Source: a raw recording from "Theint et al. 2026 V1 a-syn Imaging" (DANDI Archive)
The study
Lewy body dementias involve alpha-synuclein aggregates in cortical neurons and impaired visual perception. The authors inject primary visual cortex (V1) of Thy1-jRGECO1a mice with alpha-synuclein pre-formed fibrils, which seed aggregates, or a control solution, and image the awake mice through a cranial window over the following months.

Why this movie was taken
It is one of many recordings, made with gratings or a black screen, to compare neuronal activity between treatments and over time. Mouse 284, awake and head-fixed, 8 months after injection; the file does not say which injection. Two-photon imaging of upper-layer V1. jRGECO1a brightens in neurons and their processes when they fire; it does not report aggregates. Left: fluorescence, fixed contrast. Right: rise above each pixel's 30th percentile in this clip, black 0% to white +60%; faint flickering grain is photon noise. By protocol, gratings in one of 8 directions were shown to the opposite eye for 1 s, then 3 s of gray; onsets and directions are not in the file. Frames 257-856 of 1500, averaged in fours (about 0.4 s per frame), 59.6 s, 1.1 µm per pixel. Frames were aligned sideways; motion in depth and bleaching remain. The clip was not chosen for its content.

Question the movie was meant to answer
Which neurons and processes in this field change their activity during grating viewing, when, and by how much?

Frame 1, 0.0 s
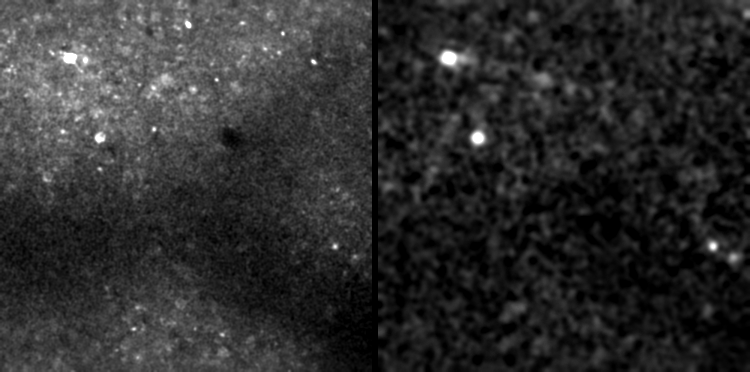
The tissue is upper-layer visual cortex of an awake mouse, where Thy1 drives jRGECO1a mainly in excitatory pyramidal neurons. When such a neuron spikes, calcium enters through voltage-gated channels, binds the sensor and brightens it, then is pumped out over a fraction of a second or more. In healthy V1, many of these cells prefer particular grating directions, so each should respond on only some of the 4-s trials. The experiment asks whether seeded alpha-synuclein aggregation alters this activity, although this mouse's treatment is unknown and the sensor cannot show aggregates.

The network is now mostly quiet, with a few structures strongly active. Two compact bodies about 15 µm across, probably somata or thick dendrites cut across, exceed the +60% ceiling; the upper one has a weaker extension beside it that may be an attached process. Two smaller spots near the opposite edge are also raised, while the surrounding neuropil, a dense mesh of fine dendrites and axons, stays near baseline. Many other bright puncta show no rise, so they may be silent processes or stored sensor or pigment. The broad dim bands are probably shadows of surface vessels, where activity would be harder to detect. Whether a grating is on cannot be told.

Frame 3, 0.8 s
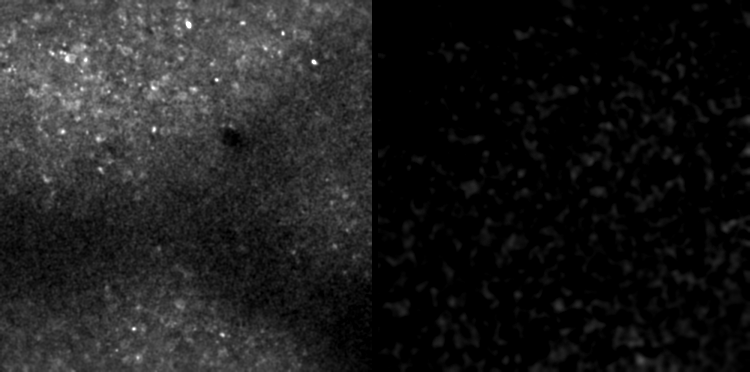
The active structures fall quiet together. Both compact bodies drop from above +60% to only about 10% above their surroundings by 0.4 s and to near baseline by 0.8 s, while the pair of small spots near the opposite edge keeps a weak rise at 0.4 s and loses it by 0.8 s. If this is neuronal, spiking has stopped and pumps and buffers are clearing calcium, so the sensor releases it and dims. The speed suits this: in other Thy1-jRGECO1a mice, V1 signals halve within about 0.1-0.2 s of their last peak (PMC6181368), so little should remain after 0.4 s. A small, dim-centred outline stays where each body was, which favours somata with sensor-poor nuclei that have dimmed in place.

By 0.8 s the neuropil has also dipped across the field, by about 7%. A shared drop in synaptic input could do this. A focus shift is less likely, because inactive puncta keep their place and brightness; the tissue looks crisper mainly because its diffuse background has dimmed. With onsets unknown, this cannot be called the end of a grating response.

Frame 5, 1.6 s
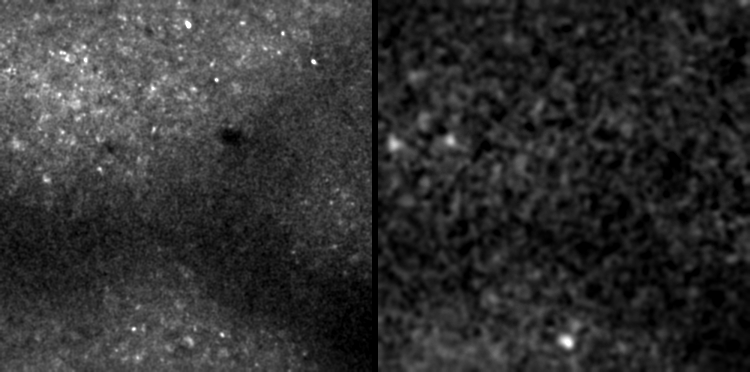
A few structures now brighten as the neuropil recovers from its dip. The clearest, a compact body about 10-15 µm across beyond the shadowed band, is weakly raised at 1.2 s and strong by 1.6 s. It has a hint of a dim centre, so it is probably a soma that has begun spiking and taking in calcium. Two smaller spots at the edge of the bright tissue rise only at 1.6 s; they could be parts of dendrites or edges of somata.

The neuropil gain is already widespread at 1.2 s, before the two spots, and reaches nearly 10% above its level at 0.8 s, as returning synaptic input could produce. Depth movement is a weaker alternative: the inactive puncta keep their brightness and the upper dim-centred body is still in place, although the dark gap changes shape a little. The body beyond the band builds over two steps, so it is the best candidate for real activity, though no grating response can be inferred.

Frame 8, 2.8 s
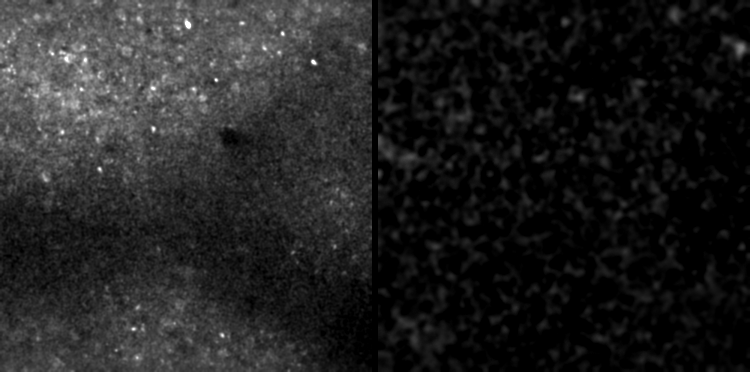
The neuropil's gain peaks and then reverses, while the individual cells take turns only briefly. The soma beyond the shadowed band has lost most of its rise by 2.0 s, with a faint dim-centred outline still in place, which supports a soma whose short burst has ended and whose calcium is being cleared. The two spots at the edge of the bright tissue fade too. One small spot across the field is strong only at 2.0 s; another near the far corner appears at 2.4 s and persists at 2.8 s, making it the better candidate for a firing process or soma edge.

The neuropil is most raised at 2.0 s, about +11%, weaker at 2.4 s, and back to baseline almost everywhere by 2.8 s, shadowed bands included. Shared synaptic input is probably waning: the inactive puncta neither dim nor brighten through this swing, so the focal plane seems to hold and the crisper look comes from a dimmer background. Two dips about 2 s apart do not fit the 4-s trial cycle by themselves.

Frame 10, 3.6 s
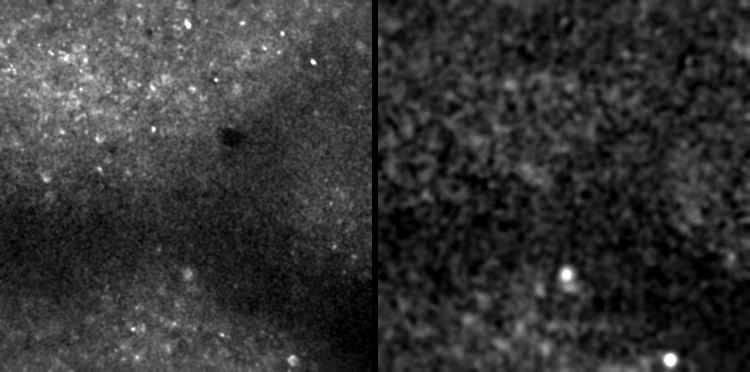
Activity passes to different cells as the neuropil recovers from its second dip. A compact body at the edge of the bright tissue is strongly raised at 3.2 s and has lost most of its rise by 3.6 s, leaving a small, dim-centred outline that marks a soma. It is the lower of the two bodies that were active at the start, so this neuron has fired twice in about 3 s. Its loss within 0.4 s is again the pace expected of this sensor in these mice, and its ring stays in place, so movement need not be invoked. A body beyond the shadowed band is weakly raised at 3.2 s and strong at 3.6 s, as calcium building up over successive spikes would produce. Another near the field's edge appears abruptly at 3.6 s.

The neuropil gain is modest at 3.2 s, about 7%, and stronger but patchier at 3.6 s, about 11%, mainly outside the shadows. The inactive puncta hold their brightness, which favours returning synaptic input, though small changes at the dark gap leave some room for drift. Staggered single-cell rises do not identify a grating onset.

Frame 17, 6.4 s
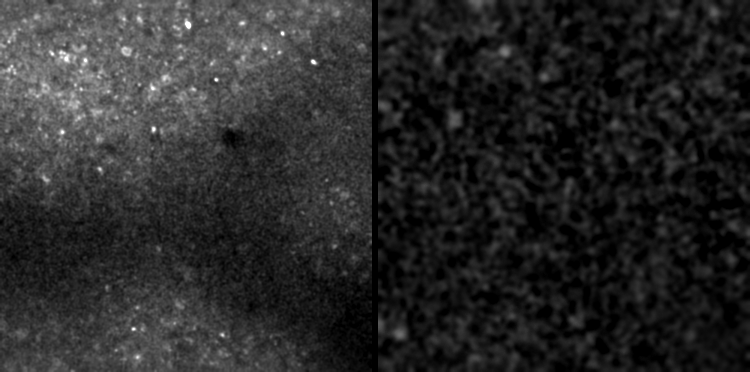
The network settles to a steady level after a scatter of brief single-cell events. The body near the field's edge gives the longest event yet: it stays at or near the display ceiling from 3.6 to 4.4 s, weakens at 4.8 s and is almost gone by 5.6 s. This sensor would dim within a few tenths of a second once spiking stopped, so so slow a decline probably means that firing tapered off. The body beyond the shadowed band halves at 4.0 s and halves again by 4.4 s, a smooth decline that suits a burst winding down. A dim-centred neighbour, probably a soma, rises more modestly from 4.4 to 5.2 s. Several spots rise only at 4.0 s.

In the bright tissue, two bodies are raised at 5.6 s; one persists at 6.0 s and fades by 6.4 s, leaving a ring that marks it as a probable soma.

The neuropil falls mostly between 4.0 and 4.4 s, then stays almost flat until 6.4 s, above the lows at 0.8 and 2.8 s. Steadier shared input with little tissue movement could explain this; no grating response can be assigned.

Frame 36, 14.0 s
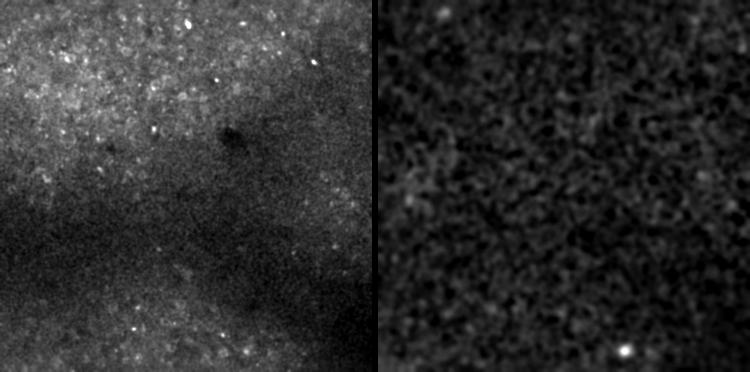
The network stays sparsely active while its neuropil signal swings broadly. Single cells or processes take turns: several bodies in the bright tissue rise at 7.2-7.6 s, one of them strong only at 7.6 s, and two adjacent spots beyond the shadowed band rise at 8.8 s. The body beyond the band that fired at 3.6 s is near the ceiling again at 13.2 s, so the same neuron has burst twice. At 14.0 s another body there, about 15 µm across, becomes strong within 0.4 s, as calcium entering a soma during a burst would produce.

The neuropil dips over most of the field at 7.6, 9.6 and 11.6 s, the last being the deepest, with broad gains between them, the largest at 10.4 s, when few cells stand out. It dips more weakly at 12.8 s and recovers by 14.0 s. The dark gap widens somewhat, but inactive puncta hold nearly the same brightness in dips and gains, so changing shared input is a better explanation than focus alone. Dips about 2 s apart come too often to mark one per trial, and no grating response can be assigned.

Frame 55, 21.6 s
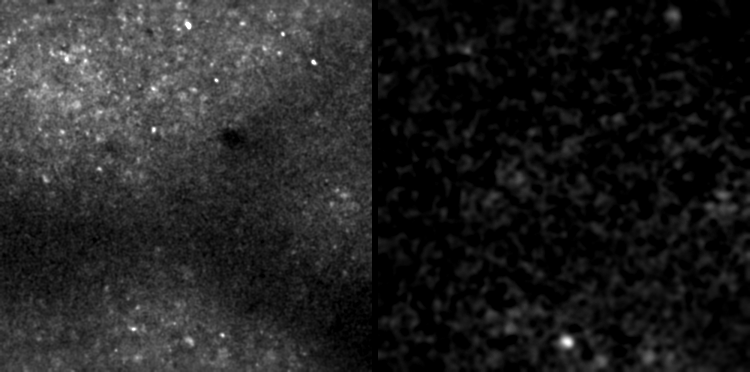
One soma now dominates an otherwise sparse network. By 15.2 s the body active at 14.0 s has lost its signal. From 15.6 to 16.8 s a cell beyond the shadowed band stays at or near the ceiling as a clear, dim-centred ring, so its soma is loaded with calcium by more than a second of firing. At 16.4 s the neuropil gains broadly and a smaller body in the bright tissue rises with several weaker patches, as a shared volley of synaptic input could produce. By 17.2 s the soma keeps only a weak rise while its ring stays in view, the fast dimming expected when spiking stops. At 18.0 s it exceeds the ceiling again and fades through 18.4 s, a second burst about 2.4 s after the first began.

The neuropil dips at 14.8 and 17.2 s, recovers at 18.0 s, and stays low from 19.2 s. Two pairs of spots in the bright tissue are raised at 19.2 s; one spot is strongest at 20.0 s and weak at 20.4 s. At 21.6 s the soma that fired at 1.6 s is strong again. Inactive puncta stay steady, so movement adds little here. No grating response can be assigned.

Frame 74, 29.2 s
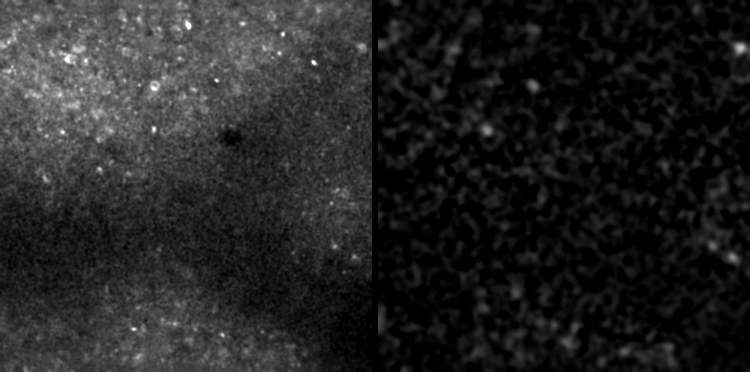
Single cells keep taking turns, and several now fire repeatedly. At 22.4 s a body near the field's edge and the upper body from the start of the clip exceed the ceiling together; the neuropil then dips almost everywhere at 22.8 s while the edge body stays raised. It fades by 24.0 s and is raised again at 26.4-26.8 and 29.2 s, which suggests separate bursts refilling one neuron with calcium. Its first two peaks are about 4 s apart, as firing on successive trials would give, but the third comes sooner.

From 23.6 to 24.4 s a local group beyond the shadowed band brightens with the neuropil around it. Two somata there are near or above the ceiling at 24.4 s, having also fired at 21.6 and 14.0 s. The inactive puncta change little, so shared local input is plausible.

A second edge body, strong at 28.0 s, is weaker at 29.2 s. A small spot in the bright tissue stays weakly raised for much of the time from 26.8 s, suggesting sustained firing. A ring-shaped soma nearby rises only modestly. No grating response can be assigned from these cells alone.

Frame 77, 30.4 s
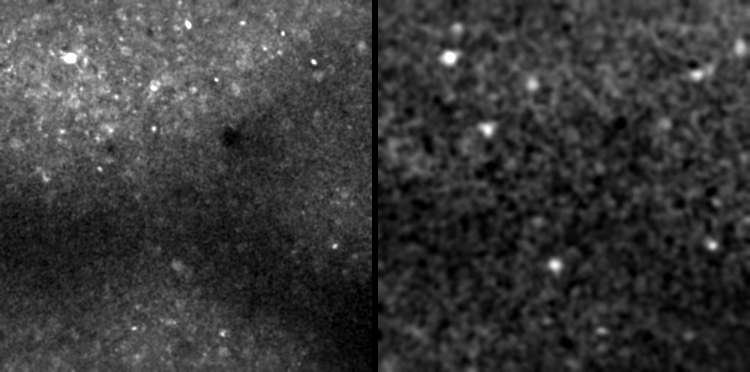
The network swings from sparse firing to a broad rise in signal, with several cells brightening at once. The ring-shaped soma in the bright tissue is modestly raised at 29.2 and 29.6 s, becomes strong at 30.0 s and weakens by 30.4 s, as calcium building up over a short burst and then being cleared would produce. The nearest edge body stays raised throughout, suggesting sustained or repeated firing.

At 30.4 s the neuropil gains almost everywhere, shadowed bands included, within about 0.4 s. A body in the bright tissue exceeds the ceiling, and another beyond the shadowed band becomes strong. A spot in the bright tissue, weak at 29.2 s and largely lost by 30.0 s, returns strongly.

A volley of shared synaptic input could recruit them together. However, some steady puncta dim, and a raised patch sits beside a newly dark one, so a small tissue shift probably contributes. No grating onset can be inferred.

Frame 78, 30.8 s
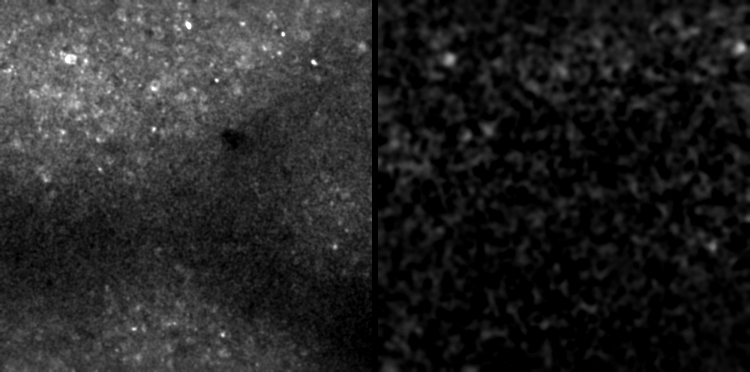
The broad rise collapses within about 0.4 s, leaving only a few cells raised. The neuropil falls from about +13% to near baseline almost everywhere, shadowed bands included. If a short volley of shared input caused the rise, this pace needs no movement: in other Thy1-jRGECO1a mice, V1 signals halve within about 0.1-0.2 s (PMC6181368). Some tissue shift did occur. The body beyond the shadowed band loses both its rise and its faint outline, the raised patch and its dark neighbour vanish together, and the dark gap regains a wider outline. But inactive puncta had dimmed by only about 5% at the peak and recover little, so movement may have added to the swing without clearly causing it.

The cells that outlast the collapse are good candidates for real firing. The nearest edge body stays raised, and the body that exceeded the ceiling in the bright tissue drops to a modest rise, with a dim centre that suggests a soma losing calcium after a burst. It is the upper body from the start of the clip. The spot in the bright tissue keeps only a weak remnant.

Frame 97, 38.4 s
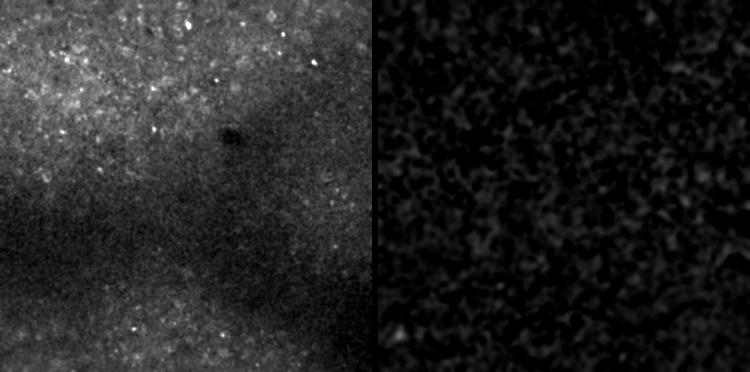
The network swings between broad gain and near silence about every 2 s, while only a few cells fire clearly. The edge body bursts again at 31.2 s. At 32.0 s a small body and an adjoining patch with a dim centre, probably a soma, rise in the bright tissue, and another body near its edge is strong. All have lost their rise by 33.2 s, as the neuropil dips almost everywhere. The neuropil gains again at 34.0 s, with one body strong beyond the shadowed band; the edge body is strong at 34.4 s and gone by 36.0 s, supporting repeated bursts that reload it with calcium.

At 36.0 s two rounded bodies, probably neighbouring somata, rise beyond the band. Both are those that burst in earlier seconds there. They are silent by 37.2 s, and the neuropil recovers only faintly by 38.4 s.

A trial rhythm is now emerging beneath these swings. Averaged over the 4-s cycles so far, neuropil is about 3% above its mean 2.0-2.4 s into each, as at 22.0, 30.4 and 34.0 s, more than chance timing would readily give. The edge body's bursts cluster at or just after that point. Inactive puncta vary by only about 5%, so movement does not explain this.

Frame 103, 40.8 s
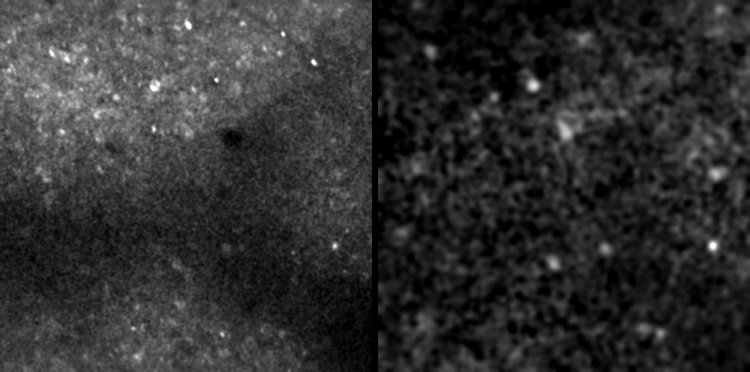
The network moves from near silence to scattered firing, with one false start. At 39.2 s the neuropil gains broadly, then loses it by 39.6 s. Inactive puncta are unchanged at the peak, so a short volley of shared input is more likely than movement. From 40.0 s the gain returns and several cells brighten, though not in step.

The best case for firing is a body in the bright tissue: it is modestly raised at 40.0 s and strong at 40.4-40.8 s, leaving a dim-centred ring, as a soma would while successive spikes load it with calcium. It is the ring-shaped soma that fired at 30.0 s. A body at the far side of the shadowed band builds similarly, from weak at 39.6 s to strong at 40.4 s. By contrast, a small spot near the field's edge becomes strong only at 40.8 s. A streak beside the dark gap also brightens from 40.4 s.

Here the tissue probably does move in depth: inactive puncta lose up to a fifth of their contrast at 40.0-40.4 s, far more than in the earlier swings, so amplitudes are less reliable. A single extra swing does not cancel the 4-s rhythm, but these rises do not identify a grating onset.

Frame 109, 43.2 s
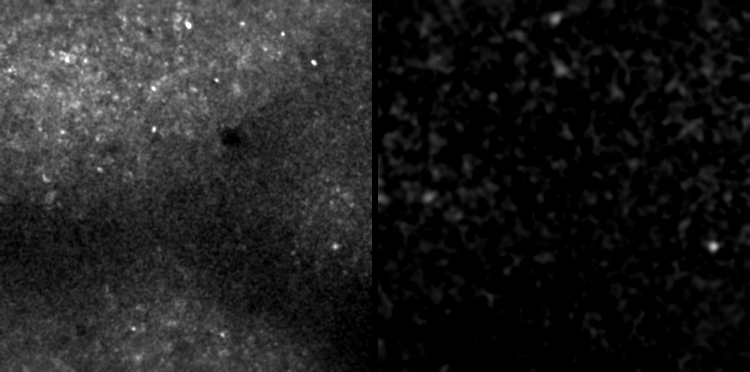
The network peaks in a relay of firing cells, then falls nearly silent. At 41.2 s a body beside the dark gap exceeds the ceiling, then declines over about a second. It grew from the streak's brightest patch, so that streak included the start of real firing.

In the bright tissue, a smaller spot is strong from 41.2 to 42.0 s. The upper body from the start of the clip, also active at 22.4 and 30.4 s, is at the ceiling from 41.6 to 42.4 s, as sustained spiking would produce. The ring-shaped soma weakens at 41.6 s and exceeds the ceiling at 42.4 s, so it either burst again or moved out of focus and back; inactive puncta remain 10-15% dimmer throughout, a sign that depth movement persists.

The neuropil gains broadly at 42.0-42.4 s, to about +13%, then dips nearly everywhere by 43.2 s. This gain falls at the same point of the 4-s cycle as earlier ones, so it may include trial-locked input. Both strongest cells lose most of their rise by 42.8 s, which this sensor's speed allows without further movement. The small spot near the field's edge remains raised, suggesting sustained activity. Without stimulus times, no cell can be assigned a grating direction.

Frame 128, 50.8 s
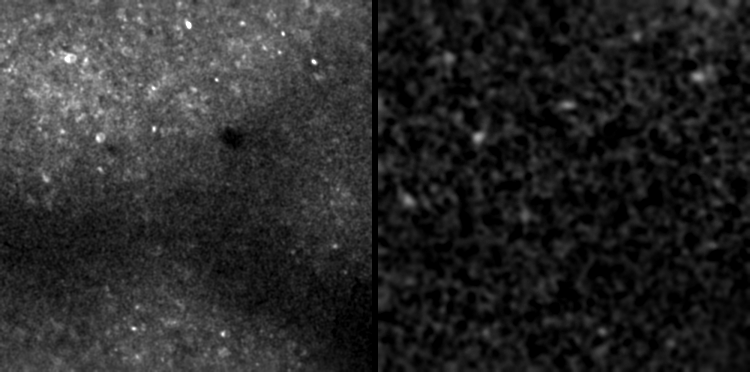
The network falls to its lowest point in the clip so far, then recovers in uneven steps as different cells take brief turns. From 43.6 to 44.4 s almost no cell or neuropil is raised, and the edge spot that outlasted the previous collapse is quiet too. Bleaching cannot explain so deep a dip, because the neuropil gains again by 45.6 s, mainly in the bright tissue. A body beyond the shadowed band is then strong and several bodies in the bright tissue rise more modestly, but none clearly keeps its rise at 47.2 s, when two other bodies beyond the band are weakly active.

At 48.4-48.8 s the gain is regional, including neuropil beyond the band and a patch near the field's edge. Local synaptic input could do this; inactive puncta are steady, but a slight tilt in depth cannot be excluded. At 50.0 s a body at the border of the bright tissue exceeds the ceiling and another nearby is strong.

By 50.8 s the neuropil is faintly raised nearly everywhere, and a dim-centred ring in the bright tissue is active. It is the lower soma seen firing at 0.0 and 3.2 s, so this neuron has burst again. A brighter ring nearby has risen only weakly, so brightness alone does not mark firing. No single event here can be tied to a grating.

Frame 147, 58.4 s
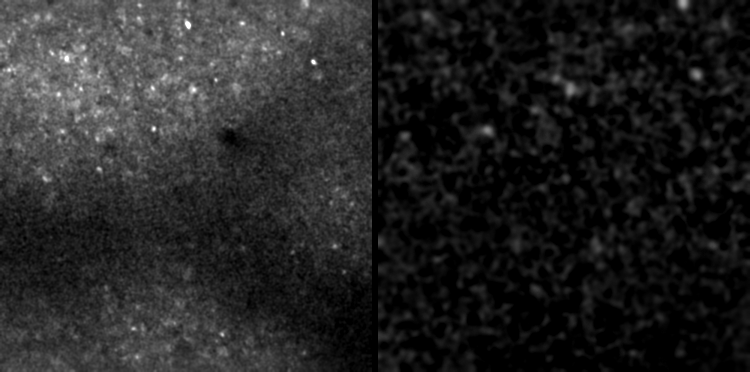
The network falls nearly silent, then recruits a local group of cells and quiets again. At 52.0-52.4 s the neuropil dips almost everywhere and the ring raised at 50.8 s is lost. Other dim-centred bodies look crisper, but inactive puncta keep their brightness, so this is mainly a dimmer background. By 53.2 s the neuropil has recovered, mainly in the bright tissue, where three bodies rise; one strengthens until 54.0 s, and none clearly keeps its rise at 54.4 s.

At 56.0 s several compact bodies beyond the shadowed band and one near the field's edge are strong together, with neighbouring neuropil raised but little gain in the bright tissue. Three of these sites also fired together at about 24 s, near the same point of the 4-s cycle, so shared local input, perhaps from a similar stimulus, could make this group spike and take in calcium. A steady punctum among them hardly changes, which favours firing, though a tilt in depth remains possible. The edge body and one other keep their rises to 57.2 s, longer than the sensor needs to dim, so they probably kept firing; the others are silent.

By 58.4 s that region is quiet and only a few scattered spots are raised elsewhere. The matching stimulus, if there was one, is unknown.

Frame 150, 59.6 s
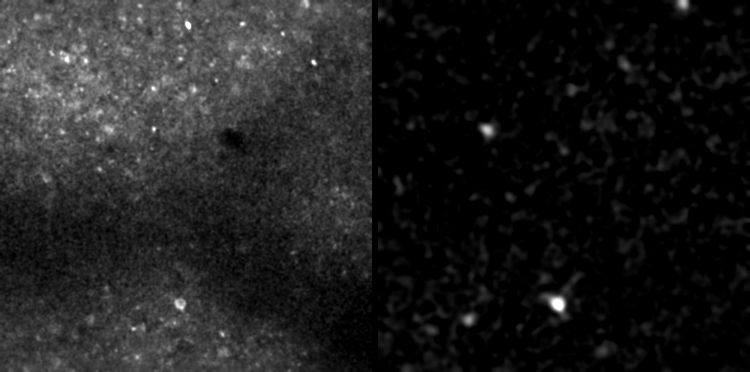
The network ends the clip sparsely active, with single cells firing while the neuropil sinks slightly. A soma beyond the shadowed band, showing no rise at 59.2 s, exceeds the ceiling at 59.6 s as a dim-centred ring. It is the soma that fired at 15.6-16.8 and 18.0 s, so it lies in the focal plane and has burst again. Short tapering extensions from it, probably proximal dendrites, are raised too, as expected when a burst opens calcium channels in both compartments. Puncta beside it stay put and inactive ones keep their brightness, so movement is not needed to reveal it. The clip stops before its clearance can be seen.

A compact body in the bright tissue gives a better-resolved rise: it is weak at 58.4-58.8 s and strong at 59.2-59.6 s, as calcium accumulating over successive spikes would produce. Another there peaks at 58.8 s, weakens by 59.2 s and is gone by 59.6 s, consistent with clearance. A spot at the field's edge stays raised, suggesting sustained activity. These staggered timings cannot by themselves be matched to a grating.

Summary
Upper-layer pyramidal neurons take in calcium when they spike, which brightens jRGECO1a; pumps and buffers then clear it. In Thy1-jRGECO1a V1 the signal halves in about 0.1-0.2 s (PMC6181368), so the 0.4-s collapses seen here suit clearance. A sparse, changing set of cells was active against widespread neuropil swings, and many fired repeatedly. The two somata above +60% at 0.0 s recurred, the upper at 22.4, 30.4 and 41.6-42.4 s, the lower at 3.2 and 50.8 s. A cell near the field's edge was strong from 3.6 to 4.4 s and nearly gone by 5.6 s. One ring-shaped soma beyond the shadowed band fired at 15.6-16.8, 18.0 and 59.6 s. Another edge body burst at 22.4, 26.8, 29.2-31.2 and 34.4 s. A ring-shaped soma in the bright tissue rose at 29.2-30.4 and 40.0-42.4 s. Several cells beyond the band rose together at 23.6-24.4 and 56.0 s. Neuropil swung by about ±10%, with a small part following the 4-s trial length. Inactive puncta mostly stayed steady, so depth movement explains little, except at 39.6-43.2 s, when they dimmed by up to a fifth.

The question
Partly, and more than single events suggest. Averaged over fifteen 4-s cycles, neuropil was about 3% above its mean at 2.0-2.4 s into each cycle, beyond chance (shuffle p about 0.003), and about a third of 87 active sites also kept time with the cycle. Grating recordings from two other mice show the same kind of locking; three black-screen recordings, two from this mouse, do not (2-6% of sites). So gratings, or something locked to them such as arousal, drove part of this activity. The clearest locked cells are the edge body active at 22.4-34.4 s and the edge cell of 3.6-4.4 s. Many strong events, including those of both starting somata and the bright-tissue ring, show no clear locking here. Peaks above +60% (including 0.0, 3.6-4.4, 15.6-18.0, 22.4, 42.4 and 59.6 s) are unmeasured. Without stimulus times, trial phase and direction preference are unknown; without treatment, any alpha-synuclein effect is untested.

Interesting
1. The same cells recur, at shared points of the cycle. Three sites beyond the band fire together near 24 and 56 s, and the edge body's bursts cluster 2-3.6 s into the cycle. They may share a preferred stimulus. Sure of recurrence, fairly sure of trial locking, unsure of direction. Test: align the full recording to stimulus times.

2. Tapering processes brighten with the soma at 59.6 s, so spikes may carry calcium into proximal dendrites. Fairly sure they belong to that cell, which was in plane at 15.6-18.0 s too. Test: faster volumetric imaging with a calcium-insensitive marker.

3. Some puncta stay bright from 0.0 to 59.6 s with almost no rise. They could be sensor stored in lysosomes, reported in Thy1-jRGECO1a mice (PMC6181368) and matched to LAMP-1 after viral expression (PMC4846379), or lipofuscin in ageing cells. Sure they are steady, unsure of identity; they are not evidence of aggregates. Test: emission spectra, then LAMP1 and phospho-synuclein staining of the same tissue.

